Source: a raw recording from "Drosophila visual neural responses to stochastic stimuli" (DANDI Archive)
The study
The authors change ion channel expression in single cell types of the fruit fly motion-detection circuit and ask how the timing of excitatory and inhibitory inputs relates to the speed tuning of the direction-selective cells T4 (light edges) and T5 (dark edges). T4 receives excitation from Mi1 and Tm3 and inhibition from Mi4 and CT1.

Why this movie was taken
It is one of many recordings across manipulated and control flies, not chosen for what it shows; it may be uneventful. This living female overexpresses the potassium channel slowpoke in Mi1, but the cells imaged are T4 and T5 in the optic lobe, with GCaMP6f (brighter when calcium rises), by two-photon at 930 nm. Left: fluorescence at fixed contrast. Right: dF/F against each pixel's 25th percentile in this clip, black -33.6%, white +183.2%, dim pixels damped. The clip covers 0 to 59.69 s (raw frames 1-780 of 12762), 4 averaged per frame, about 0.31 s each, assuming 13 Hz (the series header says 3 Hz). Frames appear already motion-corrected, so black margins and jumps may occur; stripes or uniform flicker are probably stray stimulus light. Visual stimuli were used, but what was shown here and when is not stored. Scale and orientation unknown; no structures are labelled.

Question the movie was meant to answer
Does T4/T5 calcium fluorescence change during the clip, and if so where, when and how strongly?

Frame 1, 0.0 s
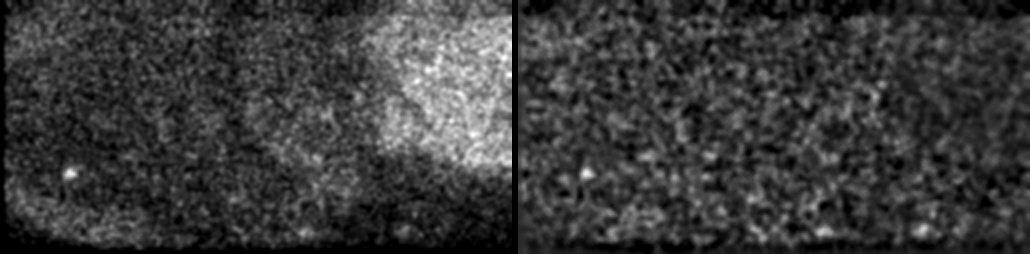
T4 and T5 are the fly's first direction-selective neurons. From other work, T4 dendrites in the medulla compare Mi1 and Tm3 excitation with delayed or spatially offset Mi4 and CT1 inhibition, while T5 does the equivalent for dark edges in the lobula. Both send axons to the four lobula plate layers, one layer per preferred direction. When an edge moves the right way, the cell depolarises, calcium enters and GCaMP6f brightens. In this fly, Mi1 overexpresses slowpoke, a calcium-activated potassium channel that probably repolarises Mi1 faster, shortening its drive to T4 and perhaps shifting T4's speed tuning. T5 lacks this Mi1 input, so it should be less directly affected.

At the start, these cells show no organised response. GCaMP6f is strongest in one broad, dense territory, probably neuropil packed with T4/T5 processes, with fainter signal across the rest. Its brightness reflects indicator amount and resting calcium together, and its dF/F is low and even, so it is near its own baseline. Elsewhere dF/F is mostly grain, expected from few photons in dim tissue. One compact spot outside that territory is raised in both views, possibly an active terminal or a brief noise event; whether it persists or recurs will help decide.

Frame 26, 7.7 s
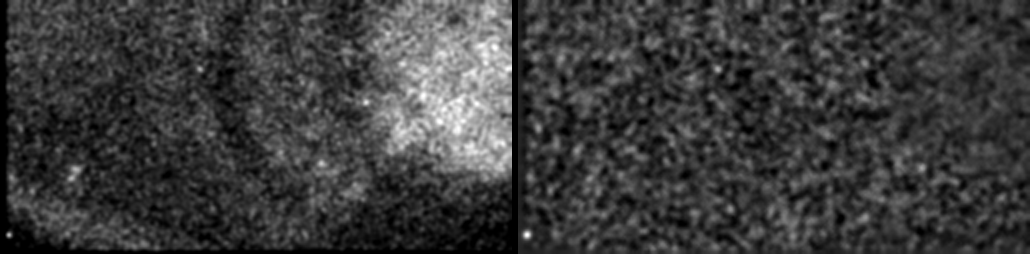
T4 and T5 mostly stay near resting calcium for these eight seconds, with one small exception. In the fainter band nearest the dense territory, a compact group of processes gains calcium from 0.9 s, peaks near 1.5 to 1.8 s at a local dF/F of about 85% against a baseline near 15%, and falls back by 2.5 s. The same place rises again at 2.8 to 3.4 s and is quiet from 3.7 s. Fluorescence rises with it both times, so this is probably a real, repeated calcium entry in one or a few cells, but nothing recorded here shows what drove it. No activity passes on to a chain of neighbours, as a travelling edge would cause. The dense neuropil keeps an even, low dF/F, and the other fainter bands, perhaps layers of T4/T5 processes, show only grain.

The compact spot outside that territory persists at the same place, so a pure noise event is unlikely: it is a small GCaMP6f-containing structure, possibly a terminal or cell body. Its dF/F drops from about 55% to 33% within the first 0.6 s and then scatters around 30% without a further clear fall. Calcium clearing from activity just before the clip would decline that quickly, and resting indicator would keep the spot visible afterwards; a slight focus shift could also contribute.

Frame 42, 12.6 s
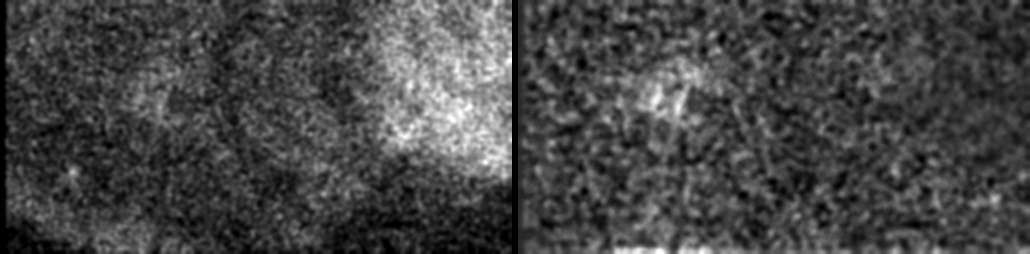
T4/T5 processes now give the first clear response of the clip: calcium rises locally, and the active site shifts across the fainter neuropil. They stay at baseline until about 10 s. A small site near the tissue's lower margin brightens at 11.1 s, an elongated patch farther along at 11.7 s, and a wider, streaky one beyond that at 12.6 s. Each fades by the next sampled frame, fitting GCaMP6f's fast decay, and all three rise in fluorescence as well as dF/F, the first approaching the top of the scale.

The optic lobe is retinotopic, so an edge probably crossed the eye and recruited neighbouring columns in turn. Tissue shift is less likely because fixed landmarks hold their place; the bright strip on the border is probably a registration effect. T4 and T5 cannot be separated here.

The dense territory stays flat, weakening my earlier reading of it as neuropil; it could instead contain cell bodies or unstimulated columns.

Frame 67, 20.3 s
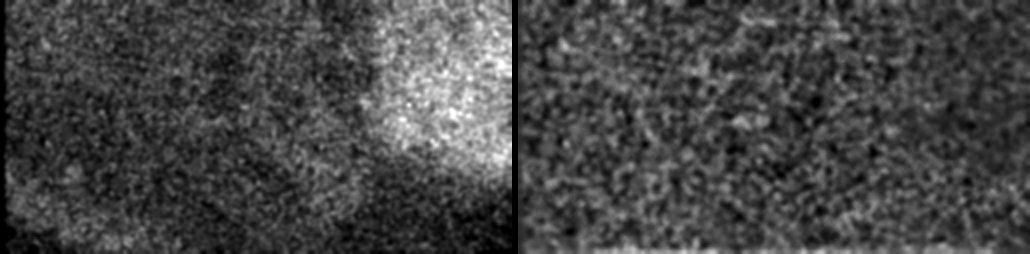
T4/T5 calcium falls back to rest within about 1.2 s of the patch at 12.6 s and shows no clear response for the next six seconds. The first sweep takes one or two weaker steps before it ends: the active patch lies farther along at 12.9 s, and a faint rise lies beyond that at 13.2 s, still moving away from the lower margin. Nothing stands clear of the surroundings by 13.8 s, and the site does not reactivate by 20.3 s. Entry had therefore stopped, leaving pumps and buffers to clear calcium while GCaMP6f released it. This brief, stepping response fits cells driven by a passing edge rather than by steady light, although the stimulus is unknown. Whether slowpoke in Mi1 shortened it cannot be judged from one fly, and the indicator's own decay would hide small timing differences.

At 20.3 s a small elongated site in the mid-field fainter neuropil rises slightly. It could be the start of another local response, but it barely exceeds the grain.

The compact spot becomes hard to see at 15.1 and 16.6 s, then returns without a lasting dF/F rise, which favours a focus shift over activity. The dense territory stays flat.

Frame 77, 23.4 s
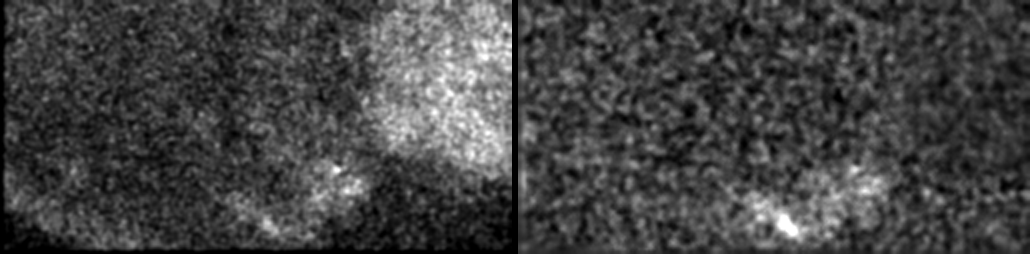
T4/T5 processes give a second clear response, broader than the first and abrupt in onset. They stay at baseline through 22.8 s. At 23.1 s a small site at the tissue's lower margin gains calcium, and by 23.4 s calcium is up along a curved stretch of the fainter neuropil just inside it, beside the dense territory. One focus reaches the top of the dF/F scale, and a wider patch nearer the dense territory rises more moderately. Both also brighten in raw fluorescence, and neighbouring tissue holds its place, so calcium entry explains this better than movement or stray light.

The margin site leads and the adjoining processes follow within 0.3 s, so drive is already passing from column to column, as an edge entering the imaged receptive fields would cause. The first sequence also began at this margin, about 12 s earlier, and moved away from it; the order seen here starts the same way.

The slight rise at 20.3 s is gone by 20.9 s, so it was probably noise. The dense territory remains flat.

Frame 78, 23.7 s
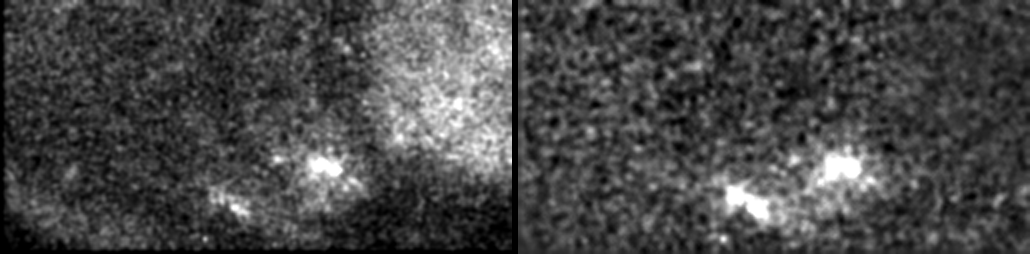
T4/T5 activity strengthens and resolves into two separate sites, both already shifting, so the lower-margin response is now a moving one. Within 0.3 s, the focus nearest the margin drops from the top of the dF/F scale to a modest level, while adjoining processes farther from the dense territory rise to the top as an elongated patch. The broad, moderate patch nearer the dense territory sharpens into a second focus that also reaches the top, displaced in roughly the same direction. Raw fluorescence rises at both sites, and the dense territory's border holds its place, so tissue shift is unlikely to explain all of this.

Two foci advancing together fit one edge probably driving matching retinotopic positions in two sets of processes, perhaps two layers or a T4 and a T5 arbor, though two visual features could do the same. The less active gap between them weakens my idea of a single, evenly recruited stretch. Calcium entry probably shifts from cell to cell as earlier ones clear theirs. The dense territory stays flat.

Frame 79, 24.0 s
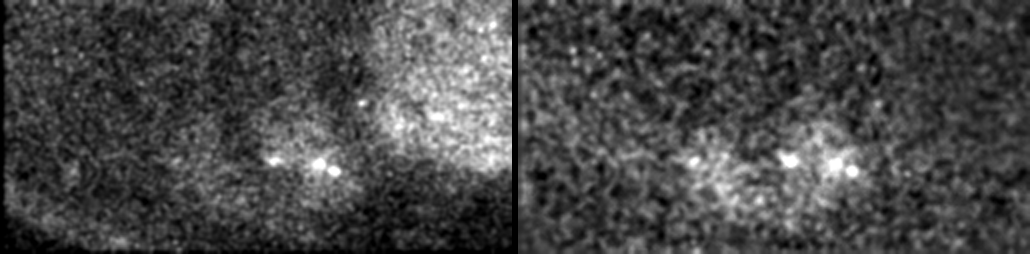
T4/T5 calcium is already falling at the strongest sites, while a weaker rise now spans much of the curved band. The elongated patch farther from the dense territory drops within 0.3 s from the top of the dF/F scale to diffuse, moderate signal. The focus nearer the dense territory breaks into two small, still-bright points in a dimmer halo. Entry has probably ended in most of these processes, leaving clearance and GCaMP6f decay, although saturation of the display hides the true peaks.

Beside that focus, on the side away from the dense territory, a compact site that was only modestly raised reaches the top of the scale without moving, and brightens in fluorescence too. It may be a bouton or a small process recruited later. A fainter point lies beyond the fading patch. Both fit activity still advancing that way, but weakly. Moderate signal now reaches into the gap, so the two foci may belong to one continuous set of processes rather than two layers. The dense territory shows no matching rise.

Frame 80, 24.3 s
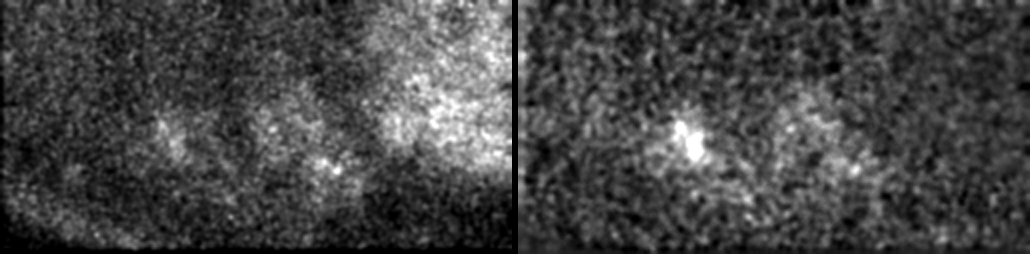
T4/T5 activity takes another step along the fainter neuropil, so the second response is still travelling. Processes just beyond the fading elongated patch, on the side away from the dense territory and the lower margin, rise within 0.3 s to the top of the dF/F scale as a two-lobed patch, and also brighten in fluorescence. It adjoins the faint point seen at 24.0 s, which was probably the leading edge of this recruitment. The tissue behind it has dimmed, as expected if an edge drives successive columns while earlier ones clear calcium.

The set nearer the dense territory advances too, but weakly. Its two bright points fade where they stand, while a moderate, arching signal now lies farther from the margin, about level with the strong patch in the other set. One edge driving both sets together therefore remains likely, with weaker drive, or processes slightly out of the focal plane, explaining the lower amplitude here.

The compact site beside them loses its sharp peak in one frame and blends into the arch, where dF/F is still near 70%. It could be a bouton or small process that was active briefly before the rest. The dense territory stays flat.

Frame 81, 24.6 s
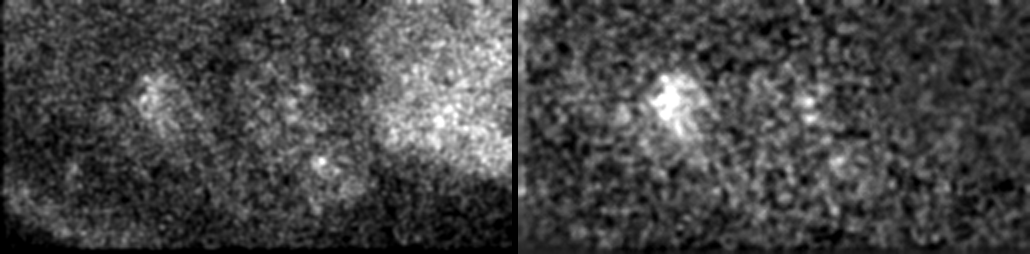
T4/T5 activity travels another step in the same direction, so an ordered sweep through neighbouring processes remains the best reading. Within 0.3 s the main lobe of the two-lobed patch falls almost to its surroundings, while processes beyond its smaller, leading lobe reach the top of the dF/F scale as a broader patch, also brighter in fluorescence. Weaker, thin streaks trail back from it through the earlier leading lobe; they are probably aligned T4/T5 neurites still clearing calcium, while entry has moved on to the newly recruited ones.

The set nearer the dense territory keeps stepping along as well. Two small points farther from the margin reach a local dF/F of about 100%, well above their resting level, so its own weak advance is real and stays roughly level with the strong patch. Behind them, the small bright structures that peaked at 23.7 s remain raised at about 65%, several times their baseline, and are still clearing calcium. They outlast the processes of the other set, so calcium is removed or re-enters differently there, or their larger signal simply takes longer to fade. The dense territory stays flat.

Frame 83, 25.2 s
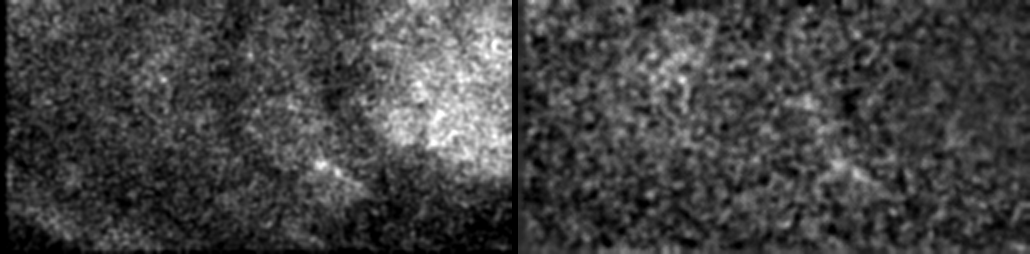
The T4/T5 sweep is ending: the last recruited processes lose calcium over about 0.6 s, and none ahead reaches comparable strength. The broad patch breaks into small bright points at 24.9 s and is a faint, patchy residue by 25.2 s, dim in fluorescence too. This decline fits GCaMP6f decay after calcium entry stops. Weak signal reaches slightly farther along the direction of travel, so the edge may have driven a few more columns feebly before leaving the imaged cells' receptive fields or stopping; processes outside the focal plane could also be involved.

The two moderate points nearer the dense territory are still in place at 24.9 s and much weaker by 25.2 s, the same brief time course as the other set.

The small structures behind them, which peaked at 23.7 s, do not share this quick return. They form a short, thin streak whose dF/F holds near 60% and edges up from 56 to 66% by 25.2 s. Calcium there is still raised about 1.5 s after the peak, and a little may be entering again, as if this neurite were driven longer than its neighbours; a small change of focus could add to the slight rise. The dense territory stays flat.

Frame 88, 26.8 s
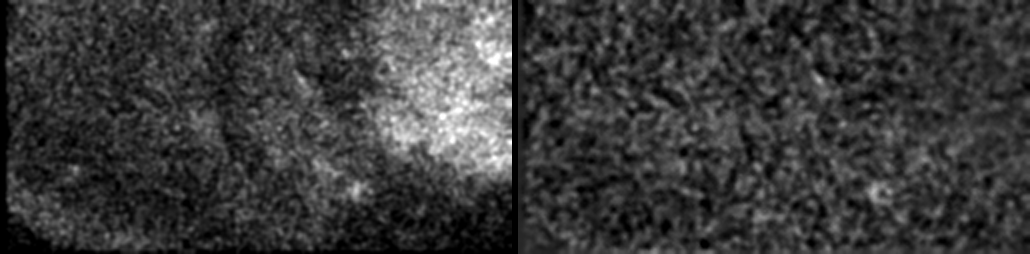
Most T4/T5 processes return to rest, so the travelling part of the second response is over. The last faint residue of the sweep thins by 25.5 s and merges with the grain by 25.8 s, and no processes farther along take over. Calcium clearance and GCaMP6f release there finish within about 1.2 s of the last strong recruitment at 24.6 s, much as after the first response. An edge leaving these cells' receptive fields or stopping would both fit.

A short row of small structures nearer the dense territory, probably varicosities on a neurite, stays active longer. These are the same points that peaked at 23.7 s. Their dF/F is about 70% at 25.5 s, 47% at 26.2 s and 25% at 26.8 s, a smooth decline towards a baseline near 15%. Two adjoining points dominate at first, and a third, toward the tissue margin, is the main one left at 26.8 s. A smooth fall over three seconds fits lingering calcium, from prolonged or repeated entry or slow clearance, better than tissue drifting through focus, though the slight rise before 25.5 s could include some focus change. The dense territory shows no clear dF/F response.

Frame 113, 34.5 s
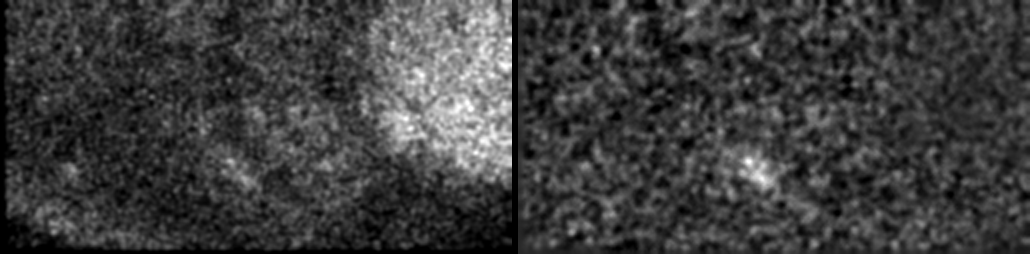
T4/T5 processes stay at rest for about six seconds, then give a third response, and this one travels toward the lower margin. From 28.0 to 33.2 s no site rises clearly above the grain. A faint rise far from the margin at 33.5 s becomes an elongated patch at 33.8 s, shifts toward the margin and saturates the dF/F scale at 34.2 s, and lies closer still, already weaker, at 34.5 s. Fluorescence rises at every step and earlier sites dim as later ones light, so an edge probably recruited successive columns in the reverse order to the first two sweeps.

The active strip is also a different one. It lies beside the strip used by the first two sweeps, nearer the dense territory, and the earlier strip now barely responds. In other work T4/T5 axons sort by preferred direction into lobula plate layers, with opposite directions in adjacent layers (PMC5582866). Two such neighbouring layers would explain this, although none is labelled here. The set nearest the dense territory shows no clear response this time.

Responses near 11, 23 and 34 s also occur at about these clip times in three other flies, including a Mi1-driver control, so a shared stimulus probably drives them. The dense territory stays flat. The row of small structures had returned to rest by 28.0 s.

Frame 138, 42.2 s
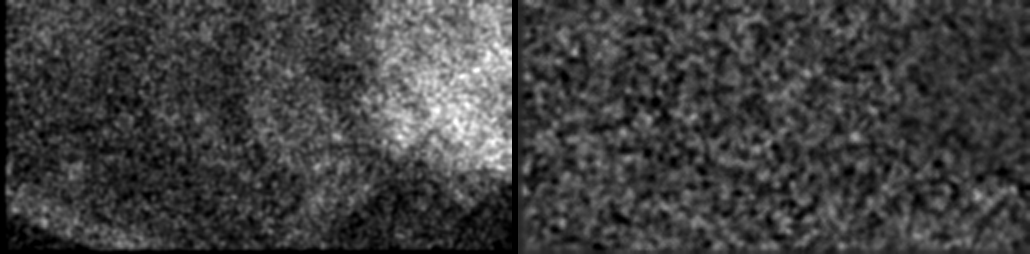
T4 and T5 finish the third response at the lower margin and then show no further activity for the rest of this interval. After the patch at 34.5 s, calcium rises weakly close to the margin at 34.8 s and most at 35.1 s, reaching about 40% dF/F over a baseline near 13%. It has faded by 35.7 s. The response is therefore a complete sweep toward the margin, crossing the imaged strip in about 1.6 s and weakening as it goes, either because drive falls off there or because those processes lie partly outside the focal plane. The two-lobed patch itself is gone by 34.8 s, so calcium entry was brief at each place and GCaMP6f decay followed quickly, about as after the earlier travelling responses.

Silence through 42.2 s is compatible with a stimulus that returns every 10 to 12 s; if that is right, these cells should respond again near 45 to 46 s.

The small structure near the outer margin is faintly visible at times without a lasting dF/F rise, fitting resting indicator and small focus changes. The dense territory stays flat.

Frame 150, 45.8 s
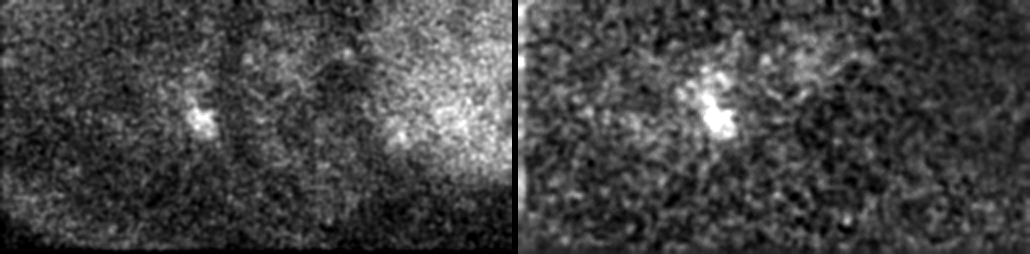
T4/T5 processes give a fourth response close to the predicted time, which strengthens the idea of a recurring stimulus, though its timing is still not recorded. They stay near rest through 44.9 s. A faint rise in the fainter neuropil far from the lower margin at 45.2 s grows somewhat nearer the margin at 45.5 s, and by 45.8 s an elongated patch nearer still reaches the top of the dF/F scale and is much brighter in fluorescence.

This order, and the weaker points left behind the strongest end, mean that activity is moving toward the margin, opposite to the first two sweeps and like the third. The patch also lies in the strip used by the third response, nearer the dense territory than the strip used by the first two. The same subset of T4/T5 processes is therefore probably recruited again by motion in the same direction, as expected if subtypes with opposite preferences end in neighbouring layers.

A broader, weaker rise nearer the dense territory repeats the paired pattern of 23.7 s, as if one edge drove two sets of processes unequally. Residual tissue movement is far smaller than these steps and no comparably bright structure lay nearby to be moved in. The dense territory shows no clear response.

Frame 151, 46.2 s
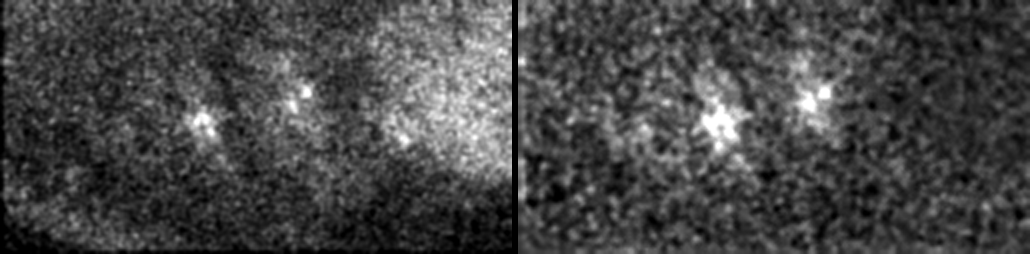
T4/T5 processes nearer the dense territory now join the fourth response in full, so two sets are active together, as in the second sweep. Within 0.3 s their broad, weak rise condenses into two adjacent foci at the top of the dF/F scale, lying closer to the lower margin than most of that earlier rise. Raw fluorescence rises at both foci too, so calcium entry is likelier than noise.

The farther patch stays strong but is more broken up and less bright in fluorescence. Its end away from the lower margin fades, while weak signal extends slightly toward that margin. Calcium is therefore clearing behind and entering ahead, and both sets move toward the margin, opposite to the second sweep. The nearer set is roughly 0.3 s behind the farther one along the band. A recurring stimulus may thus change direction. In the farther set the active strip lies beside the one used in the second sweep, so separate T4/T5 subtypes with opposite preferences, sorted into neighbouring layers, are the likeliest explanation, though no layer is labelled here.

Residual tissue movement is much too small to account for these displacements. The dense territory stays flat in dF/F.

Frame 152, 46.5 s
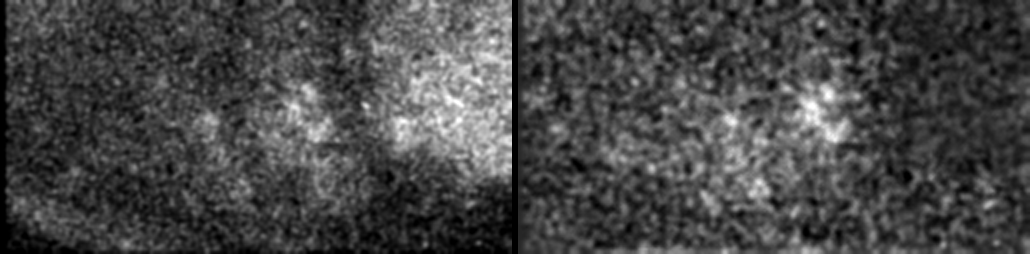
T4/T5 activity advances toward the lower margin in both sets of processes, which strengthens the reading of a fourth response travelling opposite to the second sweep. Nearer the dense territory, the two foci lose some calcium signal but stay well raised. Adjoining processes on their margin side, only modestly active at 46.2 s, now brighten in dF/F and fluorescence, so the active stretch lengthens that way, as if successive columns were being recruited.

The farther set weakens sharply: its saturated patch falls within 0.3 s to about a third of its level. Just beyond it toward the margin, calcium is still rising, to about 90% dF/F against a baseline near 11%, and diffuse, moderate signal extends farther that way. The sweep therefore continues in this set at lower amplitude. The collapse needs no focus shift, since entry that stops after a brief pulse would let GCaMP6f fall by this much between frames. The nearer set still trails along the band by roughly 0.3 s, so one edge may reach the two sets with a lag, or their cells may respond with different delays. The dense territory stays flat.

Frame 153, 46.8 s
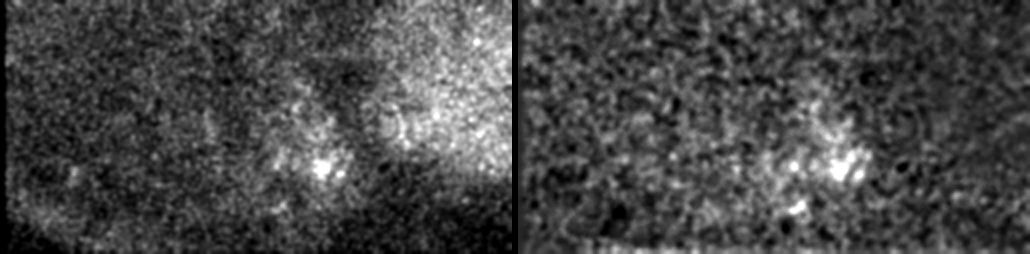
T4/T5 activity takes another step toward the lower margin, and the set nearer the dense territory now carries most of it. Within 0.3 s its two earlier foci drop to a weak trail, while processes on their margin side, only modestly raised at 46.5 s, reach the top of the dF/F scale as a compact cluster with a small satellite. The cluster is also the brightest spot of raw fluorescence outside the dense territory, so calcium entry is likelier than noise. New sites light up ahead while earlier ones dim, as expected if an edge drives successive columns; a rigid tissue shift would not leave that trail behind.

The cluster includes the small structures that answered the second sweep at 23.7 s, although motion then ran the other way. These processes are therefore driven by both directions, unlike the two neighbouring strips of the farther set. They may belong to a dendritic region where subtypes intermingle, which is a guess.

Two smaller sites also rise clearly, one beside the cluster and one closer to the margin, with a slight gain in fluorescence. The one beside the cluster was also active at 24.0 s. They may continue the farther set's weak advance or be a branch of the nearer set. The dense territory stays flat.

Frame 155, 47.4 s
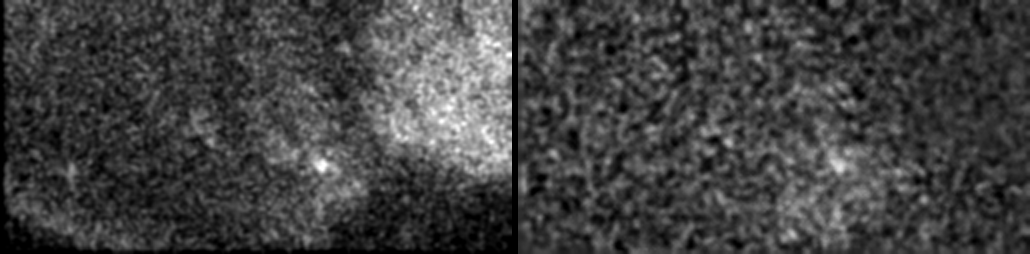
The fourth T4/T5 response reaches the lower margin and ends there. The leading cluster loses calcium where it stands: over about 0.6 s its dF/F drops from the top of the scale to a moderate, compact patch at 47.1 s, then to a small, weaker remnant at 47.4 s that is still visible in fluorescence. This decline in place fits calcium clearance and GCaMP6f decay after entry stops.

Meanwhile a broad, diffuse rise fills the tissue between the cluster and the margin. It grows from 46.5 s and is greatest at 47.4 s, at about 50% dF/F over a baseline near 13%, and right at the margin calcium is also highest at 47.4 s. The next columns are therefore driven, though less strongly than those before them, and the sweep takes about two seconds to cross the imaged tissue. Weaker drive or processes lying out of focus would both make this last step faint. An edge leaving these cells' receptive fields fits the end.

The two smaller sites of 46.8 s lose their sharp peaks by 47.1 s and merge with this diffuse rise, fitting a weak continuation of the sweep. The dense territory stays flat.

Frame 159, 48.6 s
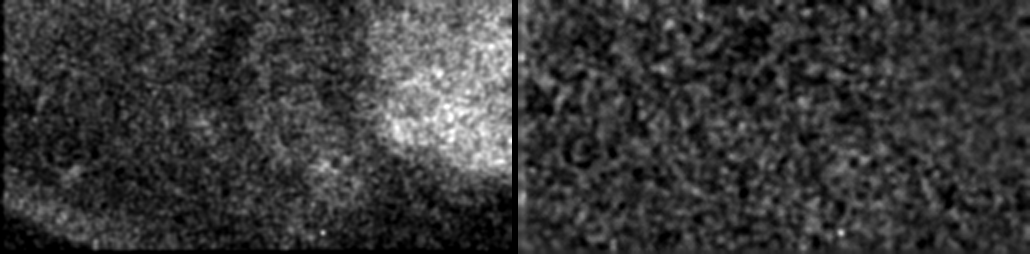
T4 and T5 largely return to rest, so the travelling part of the fourth response is over. The diffuse rise toward the lower margin falls to about half its excess by 47.7 s and to baseline by 48.6 s, and no processes farther along take over, as expected once calcium entry has stopped and clearance continues.

The small structures of the leading cluster outlast it. They stay in place at about 50% dF/F from 47.7 to 48.3 s and near 30% at 48.6 s, still above their baseline near 12%. The same structures also faded slowly after the second response, over about four seconds, while the strips farther away were back to rest in about one. A slow tail that repeats at one site favours lingering calcium there, from prolonged entry, recurrent drive or slow clearance in a small process, over a chance drift through focus. GCaMP6f itself cannot be the limit, since neighbouring processes with the same indicator recover faster. The tail says little about slowpoke in Mi1 without controls.

One pinpoint near the lower margin at 48.6 s is probably noise. The dense territory shows no clear calcium response.

